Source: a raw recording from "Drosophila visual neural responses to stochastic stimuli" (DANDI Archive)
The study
The authors image neurons of the motion-detection circuit in the optic lobe of living fruit flies viewing visual stimuli. They alter ion channel expression in single cell types to ask how input timing bears on the speed tuning of the direction-selective T4 and T5 cells.

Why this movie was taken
It is one of many recordings collected to compare manipulated and control neurons; it was not chosen for what it shows and may be uneventful. A female fly carries a dominant-negative eag potassium channel in Mi1, a medulla neuron that excites T4. Mi1 expresses GCaMP6f (grey, brighter when calcium rises). One panel, two-photon fluorescence at 930 nm. Visual stimuli were used in the session, but what was shown during this clip, and when, is not stored. The clip is an excerpt (raw frames 8217-8996 of 10105), 4 raw frames averaged per movie frame, about 0.31 s apart, for 59.69 s; times assume 13 Hz (the series header says 3 Hz, taken to be an error). Frames appear already motion-corrected, so black margins and jumps may occur; bleaching was not corrected. Contrast is fixed within the clip. Horizontal stripes or uniform flicker are probably stray stimulus light. Scale and orientation unknown; no structures are labelled.

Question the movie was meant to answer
Does calcium in Mi1 neurons carrying this channel manipulation change during a visual-stimulus session, and if so where and with what time course?

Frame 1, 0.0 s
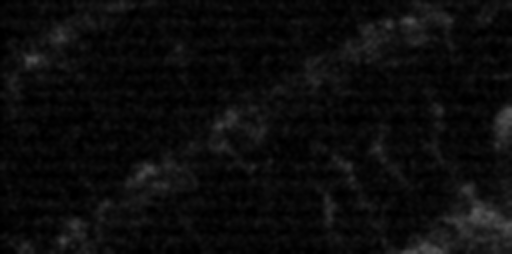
Mi1 neurons repeat once per visual column, each sending one neurite from a cell body in the medulla cortex through the layered neuropil, with dendrites in M1 and M5 (PMC7655108) and output near M9-10. In other work, L1 releases glutamate, and brightening, which quiets L1, depolarises Mi1. Glutamate-gated chloride channels and GABA receptors both contribute to this sign inversion (PMC6845231). Mi1 signals mostly with graded voltage; calcium enters and it releases acetylcholine onto T4 dendrites in M10, one of the differently timed inputs T4 compares to detect motion. Eag potassium channels help repolarise membranes, so the dominant-negative subunit should weaken that current and could reshape or prolong Mi1 responses. GCaMP6f reports the resulting calcium, not voltage, and adds its own lag.

Here Mi1 shows mostly low GCaMP6f signal, though one frame cannot separate rest from weak expression. The signal gathers in clumps along an oblique band, probably neighbouring columns' arbors in one layer, with part of a second band beyond it and a brighter mass on the other side, probably another arbor layer. Thin strands between them are probably connecting neurites. A rounded profile lies in that gap, level with these neurites. Mi1 cell bodies sit outside the neuropil, so it is a soma only if the mass is really cortex; a thick or looped neurite is as likely.

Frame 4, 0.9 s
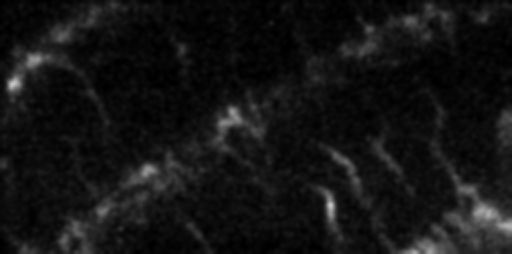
Mi1 columns brighten in two stages, which may be calcium entering different columns at different times, although tissue moving into focus probably adds to it. Within about 0.3 s, GCaMP6f signal roughly doubles in the neurites, the bright mass they join and the main band. The second band's outer arbors brighten mainly by 0.6-0.9 s, about threefold in all, together with the thin strand that leaves them. By then the far end of the main band and the neurites nearest it have levelled off or begun to fade. Because that strand and those arbors appear to belong to one column, a separately timed drive to that column would fit.

Segments of other neurites come and go, however, as expected if the brain shifts in depth. The rounded profile stays level or dims slightly, so the rise is not a uniform gain in light.

If calcium rose, graded depolarisation opening calcium channels is the likely cause. One rise cannot show whether weakened Eag current shaped it.

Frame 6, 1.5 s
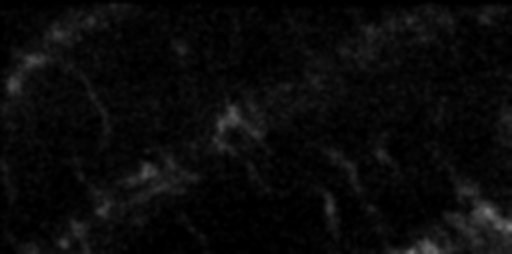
Mi1 calcium may be falling back, but much of this drop is probably the brain moving through the focal plane. From 0.9 to 1.2 s the neurite joining the mass loses about half its GCaMP6f signal and the second band's arbors lose about a quarter, while the rounded profile holds nearly steady, which would fit Mi1 repolarising and clearing calcium. By 1.5 s nearly everything has dimmed together: arbors, neurites, the bright mass and also the rounded profile, which had not shared the earlier rise.

Calcium decay alone would be unlikely to hit all these structures together. It also would not reveal new structure, yet a short neurite piece appears below the central arbor and parallel strands emerge within the main band as other neurites break up. The central arbor keeps more of its signal than the second band, either because it stays nearer focus or because its column's calcium remains higher.

This weakens the case that the earlier rise was all calcium, and the fall cannot be used to judge repolarisation with weakened Eag current.

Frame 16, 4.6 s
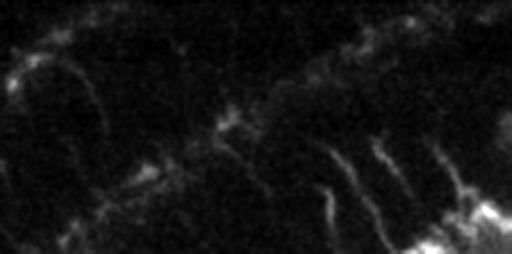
Calcium in Mi1 may climb over the second half of this interval, after the tissue largely returns to focus. By 1.8-2.2 s, neurites lost at 1.5 s are back and the rounded profile briefly shows a brighter edge, as when the plane cuts it at another depth. Such abrupt recovery supports depth movement as a cause of the earlier drop.

From 3.4 to 4.6 s the bright mass roughly doubles, with a pause at 4.3 s, while the fork where its neurite joins keeps much the same form. The neurites and the second band's outer arbors brighten mainly in the last 0.3 s. The central arbor gains earlier, by about half from 3.4 to 4.0 s, and little at the end, and the rounded profile fades after 4.0 s, so a uniform light increase does not explain the change.

Graded depolarisation admitting calcium could produce this, most strongly in the mass, but residual focus drift could contribute. Without stimulus timing or a control, the rise cannot be attributed to weakened Eag current.

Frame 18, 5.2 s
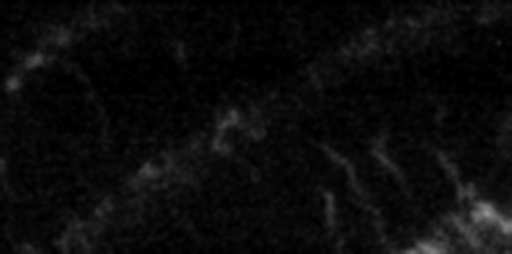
Mi1 signal falls almost everywhere here, through lower calcium, movement out of the focal plane, or both. At 4.9 s the bright mass, neurites, arbors and the rounded profile all lose roughly a quarter to nearly half of their GCaMP6f signal, and by 5.2 s they lose a similar share again. Mi1 repolarising, calcium channels closing and calcium being cleared would fit, and GCaMP6f can decay within a few tenths of a second, so speed alone does not exclude this.

Yet faint strands emerge between the two bands at 4.9 s. By 5.2 s the rounded profile has nearly vanished, the central arbor has become a hooked outline without most of its descending neurite, and the fork at the mass has changed shape. Calcium clearance would dim these structures without remodelling them.

Like the drop ending at 1.5 s, the loss is joint. Recurrent brain movement or repeated drive could both produce this, perhaps together, so the rise to 4.6 s also remains uncertain as a calcium response.

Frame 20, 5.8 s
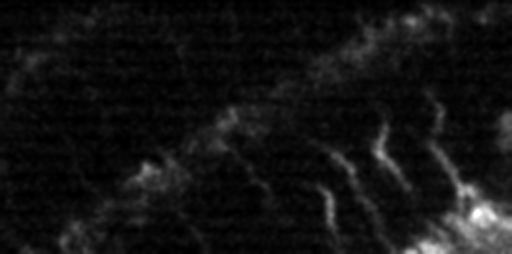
Mi1 columns near the bright mass switch on abruptly here, and a calcium rise is the leading explanation. Little recovers by 5.5 s. Within the next 0.3 s the neurite joining the mass brightens about threefold, and its upper stretch and a neighbouring neurite five- to eightfold, while the mass and the far main-band arbors roughly double and the rounded profile reappears. The extra neurite segment that emerges may have been too dim to see before, so calcium filling it is as good a reading as movement.

The second band does not join in: its arbors fade slightly. A return to focus should not spare one set of columns unless the tissue tilts, whereas columns viewing different parts of a stimulus could respond differently.

Faint horizontal striping, which may be stray stimulus light, is present as well. If the screen brightened for these columns, L1 would release less glutamate and Mi1 could depolarise and admit calcium. That link is a guess, and a single onset cannot show an Eag effect.

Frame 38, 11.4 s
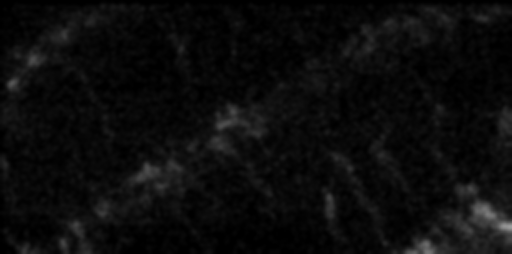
Mi1 columns near the mass stay active for about five seconds and then switch off as the second band briefly switches on. From 5.8 to 10.8 s their connecting neurites mostly keep several times their GCaMP6f signal at 5.5 s, as sustained graded depolarisation with calcium entry would produce. The mass's brightest spot fluctuates on top of this: it peaks again at 7.4 s, halves by 8.0 s, and recovers at 9.2 and 10.8 s, so there is no steady decline. The neurites dim with it around 8.0 s, which leaves these dips open to movement as well as calcium. The rounded profile changes form, from filled to a bright rim, at 8-10 s, so the plane also shifts.

The second band's outer arbors stay low from 8.3 to 10.5 s, then more than double at 10.8 s. By 11.1-11.4 s the neurites near the mass, the far main-band arbors and the profile lose most of their signal. An exchange of activity between columns would fit, although the last step dims almost everything and probably includes movement. No Eag effect can be read from one such episode.

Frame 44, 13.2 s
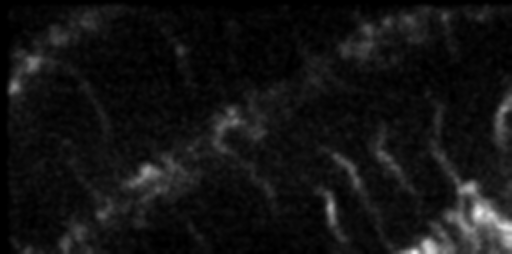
Mi1 neurons regain signal unevenly, through partial return to focus, rising calcium, or both. Connecting neurites and the mass strengthen at 12.0, 12.6 and most at 13.2 s, weakening at 12.3 s and slightly at 12.9 s. The second band's outer arbors rise and fall on the same beat. Because both sides change together, a brain moving back and forth through the focal plane is a good explanation; muscle-driven pulsation is a possible cause, though this sampling may misrepresent its rhythm. GCaMP6f could also partly follow repeated depolarisation at this pace.

The columns do not return to the earlier balance, however. The upper stretch of the neurite joining the mass and the neurite beside it stay well below their signal at 10.8 s, while the second band comes close to its own. That would fit calcium remaining low in the columns near the mass.

By 13.2 s the mass more than doubles over 11.7 s and the rounded profile returns as a bright rim, while the central arbor gains about a quarter. One brief peak gives no measure of repolarisation with weakened Eag current.

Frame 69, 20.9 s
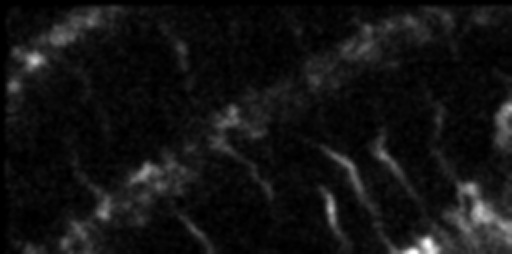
Mi1 columns near the mass switch on a second time and stay active for about five seconds, so these changes begin to look repeated rather than random. After a joint dip at 14.5 s everything brightens at 15.4 s. By 16.0 s the columns separate: the upper stretch of the neurite joining the mass, the neurite beside it and the far main-band arbors are still rising, while the second band's outer arbors drop by half and stay low until 19.7 s. This comes about ten seconds after the similar onset at 5.8 s, which favours repeated visual drive with graded depolarisation and calcium entry in some columns.

From 20.0 to 20.9 s the second band more than doubles and its neighbouring main-band arbors rise. The neurites near the mass peak at 20.6 s and then dim, as at 10.8-11.1 s. Columns seeing different parts of a stimulus could alternate in this way, and a repeated tilt of the tissue could imitate it.

The rounded profile's rim thickens by 20.9 s, so the plane does shift somewhat. Striping is often present during this active spell, as it was from 5.8 s. No Eag effect can be isolated.

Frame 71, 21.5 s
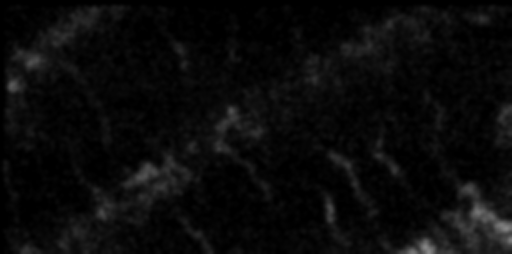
Mi1 columns near the mass switch off here about five seconds after they switched on, with a joint drop in signal on top. The neurite joining the mass and its neighbour lose well over half of their GCaMP6f signal between 20.9 and 21.5 s, continuing a fall that began as the second band brightened. This repeats the sequence of 10.8-11.4 s and would fit Mi1 repolarising, calcium channels closing and calcium being cleared.

The second band's arbors also lose much of their late gain, and by 21.5 s the mass, the far end of the main band and the rounded profile dim further. A thin neurite running from the second band toward the main band becomes clearer at 21.2 s as its surroundings fade, which calcium clearance alone would not readily do. Movement out of the focal plane therefore probably contributes to the joint loss.

The main-band arbors between the central arbor and the second band keep more of their signal, from focus or from calcium lingering in those columns. With the two causes mixed, repolarisation with weakened Eag current cannot be measured.

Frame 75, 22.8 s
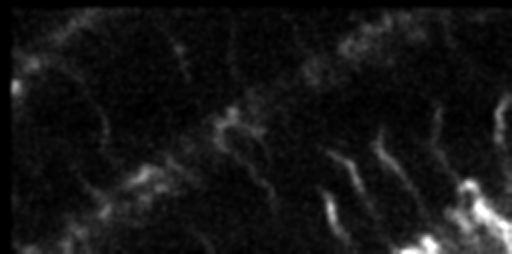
Mi1 neurons regain signal across most compartments, so the rise is widespread rather than confined to the mass. From 21.5 to 22.5 s the mass and its processes recover in steps, lengthening and rejoining as expected when tissue moves back into plane. By 22.8 s the mass, its looped edge and the neurites beside it brighten sharply, by about one half to more than twofold. The central arbor, the main band and the second band gain about a third in the same step. Return to focus explains such a shared gain well, though calcium entering many columns at once could do it too.

The upper stretch of the neurite joining the mass stays far dimmer than it was at 20.6 s relative to the rest, so the columns near the mass have not returned to their active state.

The rounded profile now narrows to a bright, beaded strand with a faint continuation toward the mass, resembling its neighbours. That favours a neurite, or a wall of a larger body cut edge-on. Eag's contribution remains unresolved.

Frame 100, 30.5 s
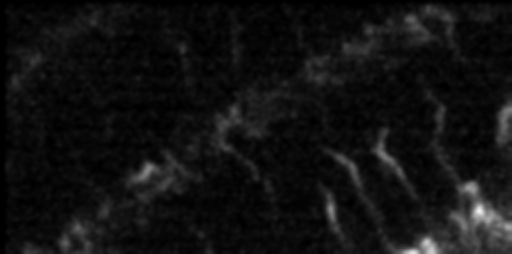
Mi1 columns near the mass switch on for a third time, which reveals a rhythm of about ten seconds. The mass stays high, apart from a dip at 23.7 s, until 24.6 s and then dims. Within 0.3 s at 25.8 s, the neurite joining the mass, its neighbour and the rounded profile brighten again, the last three rising about one-and-a-half- to threefold, and the far main-band arbors nearly double. The second band does not rise and falls by nearly half by 26.5 s. Similar onsets came at 5.8 and 15.4-16.0 s. So regular a cycle is best explained by the visual stimulus, with brightening for these columns quieting L1, depolarising Mi1 and admitting calcium.

The raised state lasts to 30.5 s, with brief fluctuations: most of these structures dip at 26.8 s and 27.7 s and strengthen at 28.6-29.2 s. The new stretch of neurite beyond the bend persists throughout, as it would if a dim process had filled with calcium. The second band and the column beside it remain low. They may view a part of the screen in opposite phase, or receive inhibition from their surroundings.

A tilt of the brain triggered by the stimulus could imitate this, and without a control no Eag effect can be assigned.

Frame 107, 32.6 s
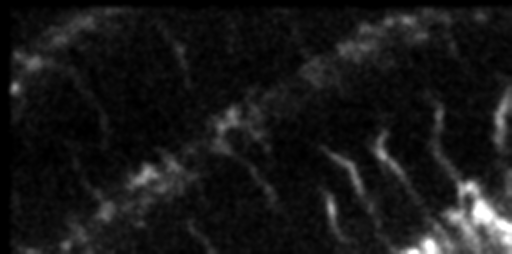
Mi1 activity passes from the columns near the mass to those of the second band, and then signal rises everywhere at once. From 30.5 to 31.1 s the second band's outer arbors nearly triple, while the upper stretch of the neurite joining the mass, its neighbour and the rounded profile start to fall, losing most of their signal by 31.7 s. Similar exchanges came at 10.8 and 20.9 s, again about five seconds after the columns near the mass had switched on. A stimulus that alternates every five seconds would explain this, with one group of columns losing calcium as another gains it.

From 32.0 to 32.6 s the mass brightens, but the rise is not local. The neurites near it and the rounded profile roughly double, proportionally more than the mass, and the central arbor, main band and second band gain as well. Calcium entering all columns together is possible; the tissue coming into better focus is at least as likely. The peak also reaches the top of the display range in the mass, so its true height is unknown.

The profile becomes a long strand again, with a downward continuation, as a neurite would. No Eag effect can be judged.

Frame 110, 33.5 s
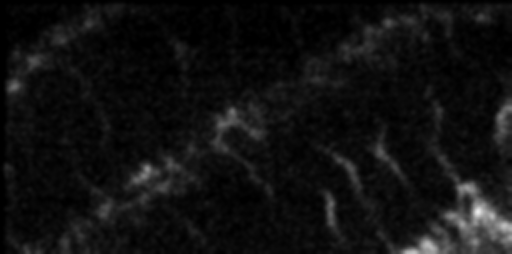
Mi1 signal falls just after the 32.6 s peak in nearly all compartments, as either brief calcium clearance or a focus shift could cause. The mass loses almost a third of its signal within 0.3 s, partly recovers at 33.2 s and dims again by 33.5 s, while its loop and attached neurite keep their course. Mi1 repolarising, with calcium channels closing and calcium being cleared, could do this, and GCaMP6f could follow it.

However, the connecting neurites, most main-band arbors and the second band dim with the mass, so the drop is not confined to one layer or column. By 33.5 s the central arbor keeps much of its signal and sharpens into a hook, and a thin strand emerges beside the far end of the main band, as when the plane of section shifts.

The rounded profile curves around a darker interior again, so its form follows the plane and does not settle what it is. Rise and fall form a brief transient shared by the whole field, and without a control its decay cannot be credited to weakened Eag current.

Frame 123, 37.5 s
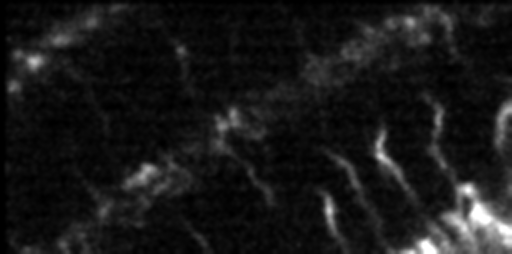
Mi1 columns near the mass switch on for a fourth time at 36.0 s, ten seconds after the third. The mass fades to 34.8 s, and a brief shared peak at 35.1 s, second band included, subsides by 35.7 s. Then within 0.3 s the upper stretch of the neurite joining the mass and its neighbour nearly double, the rounded profile, mass and far main-band arbors gain by half or more, and the second band falls by a third. Graded depolarisation with calcium entry in some columns, as others lose their drive, fits both the pattern and the timing.

The rounded profile is filled at both 35.7 and 36.0 s, so the onset arrives without an obvious change in the plane. It becomes an arch around a darker interior only at 37.5 s. A soma cut first through cytoplasm and then through its nucleus would look like this, but its place between two probable arbor layers argues against one.

The signal dips at 36.9 s and peaks at 37.5 s in almost every compartment, the second band included. As at 32.6 s, so general a peak may be a return to focus. Eag's contribution remains unresolved.

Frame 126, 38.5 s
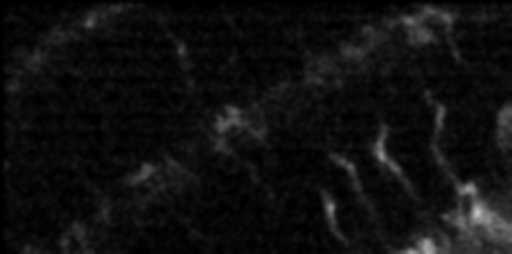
Mi1 signal subsides from the shared peak at 37.5 s, most in the second band and least in the neurites near the mass. The second band's outer arbors lose about three quarters of their GCaMP6f signal by 38.5 s, and the mass nearly half. The upper stretch of the neurite joining the mass holds its signal to 37.8 s and still keeps about two thirds at 38.5 s. The columns near the mass therefore remain above their level before 36.0 s, as sustained depolarisation would predict, while the brief gain elsewhere is lost.

Part of the drop is movement. The rounded profile's arch blurs by 37.8 s and becomes a filled, dimmer profile by 38.2 s, and the central arbor keeps much of its signal while its descending neurite nearly vanishes. These are changes of form that falling calcium would not cause.

The alternation between arch and filled profile tracks depth well whether it is a cell body or a looped neurite. Because form and brightness change together, this decay cannot measure repolarisation with weakened Eag current.

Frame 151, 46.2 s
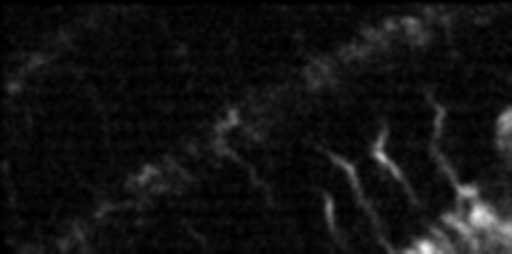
Mi1 columns near the mass switch off and on again within this interval, keeping the ten-second rhythm. They stay raised to 40.3 s, then by 41.2 s the upper stretch of the neurite joining the mass, its neighbour and the rounded profile lose about three quarters of their signal. The second band's outer arbors rise from 40.9 s to a peak at 42.2 s, nearly four times their level at 40.0 s. With the mass and central arbor brightening as well at 42.2-42.5 s, calcium in those columns and some return to focus may combine.

All compartments then fade in steps to a minimum at 45.2 s, the lowest signal so far. Such a shared loss favours movement out of focus, though low calcium would add to it. At 45.8 s, within 0.3 s of little signal, the neurites near the mass brighten four- to fivefold, the profile almost fourfold and the mass more than twofold, while the second band barely changes.

The profile is filled before and after this onset, so it is not explained by an obvious change of plane. Repeated visual drive, depolarising some Mi1 columns and admitting calcium, remains the best reading. Eag's effect is unresolved.

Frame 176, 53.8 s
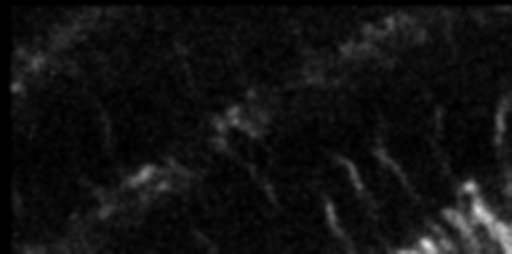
Mi1 columns near the mass stay active to about 50 s and then hand over to the second band, while the mass follows a slower course of its own. The mass and its loop brighten to a peak at 48.0-48.3 s and lose almost half by 49.8 s. Over the later part of this fall the neighbouring neurite and the rounded profile double, so the mass does not simply lose focus with the rest. Calcium clearing from the mass's arbors would fit. However, the profile turns from filled to rim-like by 48.3-48.6 s and the neurite joining the mass fades, so the plane moved and a tilt could produce these opposite changes.

From 49.8 to 50.8 s the neurites near the mass lose more than half of their signal, and by 51.4 s the second band's outer arbors have nearly tripled, with a curved strand emerging beside them. This matches the exchanges near 10.8, 20.9 and 30.8 s and probably reflects the stimulus cycle rather than a new drift.

The mass fluctuates from 52.6 to 53.8 s along with most other structures. Without a control, none of these decays can be tied to weakened Eag current.

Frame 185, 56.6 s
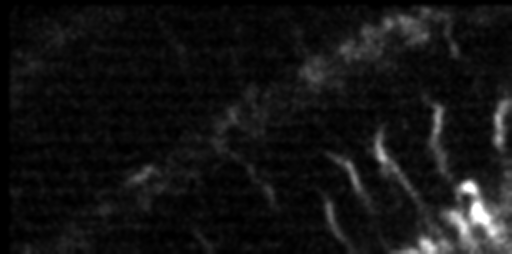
Mi1 columns near the mass switch on for a sixth time at 56.0 s, after a brief rise shared by the whole field. At 54.2-54.5 s the mass, its loop, the neurites, the second band and much of the main band brighten together, and most have faded by 55.1 s, so a short return to focus could explain this rise.

The later one is different. Within 0.3 s at 56.0 s the upper stretch of the neurite joining the mass and its neighbour brighten about threefold, and the attached lower stretch and the rounded profile about twofold. The loop and far main-band arbors gain by more than half, while the central arbor is unchanged and the second band falls by more than half by 56.3 s. The same division and sharp onset came at 25.8, 36.0 and 45.8 s. A stimulus repeating every ten seconds, depolarising these Mi1 columns as others lose their drive, explains the regularity better than chance tilt, although a tilt evoked by the stimulus cannot be ruled out.

The raised state persists at 56.6 s. Eag's effect stays untested, because a response alone needs a control for comparison.

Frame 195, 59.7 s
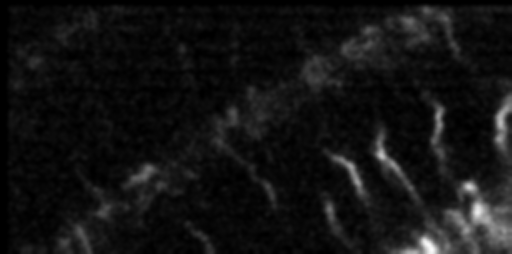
Mi1 columns near the mass stay active to the end of the clip, with calcium probably highest at 57.5-58.2 s. The neurites, the rounded profile, the far main-band arbors, the mass and its loop all peak then, while the second band stays low. The mass and loop reach the top of the display range, so their true peak is hidden.

The later fall is uneven. A dip at 58.5 s is shared by nearly all these structures and recovers by 59.1 s. At 59.4 s most lose about half of their earlier signal together, the rounded profile and main-band arbors included. By 59.7 s the profile and the neurites near the mass have regained much of it, while the loop and the process below it remain at little more than half. That lag could be calcium clearing locally, but the attached neurite's lower stretch stays dim too, so tilt may contribute.

Across the clip, these columns rise at 5.8 s and about every ten seconds after, for about five seconds each time, with the second band mostly in opposite phase. Visual drive is the best explanation, with movement adding brief joint dips. Without a control, neither rise nor decay can be credited to weakened Eag current.

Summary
Mi1 neurons relay brightness increases. In other work, light quiets L1, its glutamate release falls, and Mi1 depolarises in a graded way, admits calcium and releases acetylcholine onto T4. Weakened Eag current could prolong this depolarisation; GCaMP6f reports only the calcium that follows.

Here Mi1 signal follows a rhythm of about ten seconds. Neurites between the bright mass and the main band, the main-band arbors above them and the rounded profile brighten at 5.8, 15.4-16.0, 25.8, 36.0, 45.8 and 56.0 s, usually within 0.3 s, and stay raised for about five seconds. On average they are about 1.5 to 3 times brighter in the raised half. The mass changes less in proportion, by roughly a quarter, and its loop by almost half. The second band's outer arbors and the strand joining them do the reverse: they rise near 10.8, 20.9, 31.1, 42.2 and 51.4 s.

On top of this come brief changes shared by nearly all structures, such as the losses at 1.5 and 45.2 s and the peaks at 32.6 and 37.5 s. Brain movement probably causes much of these.

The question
Yes, probably. GCaMP6f signal in Mi1 changes with a ten-second cycle, most strongly in the columns near the mass, with an opposite change in the second band's column. Onsets take about 0.3 s, the raised state lasts about five seconds, and the fall takes roughly 0.5-1 s. The spatial pattern repeats closely from cycle to cycle. The rounded profile's change between rim and filled form, a sign of depth, does not follow the cycle, which favours calcium over movement. Clips from other flies, including a control and one with another manipulation, show a ten-second rhythm too, so it probably comes from the visual stimulus. A tilt evoked by the stimulus is not fully excluded. The stimulus itself is not stored, and with a similar rhythm in a control the movie shows no Eag effect.

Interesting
First, some columns gain signal while the second band's column loses it. The stimulus might reach them in opposite phase, or a bright surround might inhibit that column. Confidence in the opposition is fairly high, but low in its cause. Mapping each column's receptive field with small spots, then presenting full-field flashes, would separate these.

Second, joint dips and peaks lasting under a second interrupt the cycle. Muscle contractions or bouts of behaviour could move the brain, and flies do have muscles that move the retina, including spontaneously (PMC10103069). I am fairly confident of some movement but not of its source. A calcium-insensitive red marker, volumetric imaging and filming of the fly would test this.

Third, the rounded profile brightens with the neurites beside it and lies between two probable arbor layers, where an Mi1 cell body would be unexpected. It may be a looped neurite of the next column; its rim and filled forms still allow a cell body if the mass is cortex. A nuclear marker would decide.

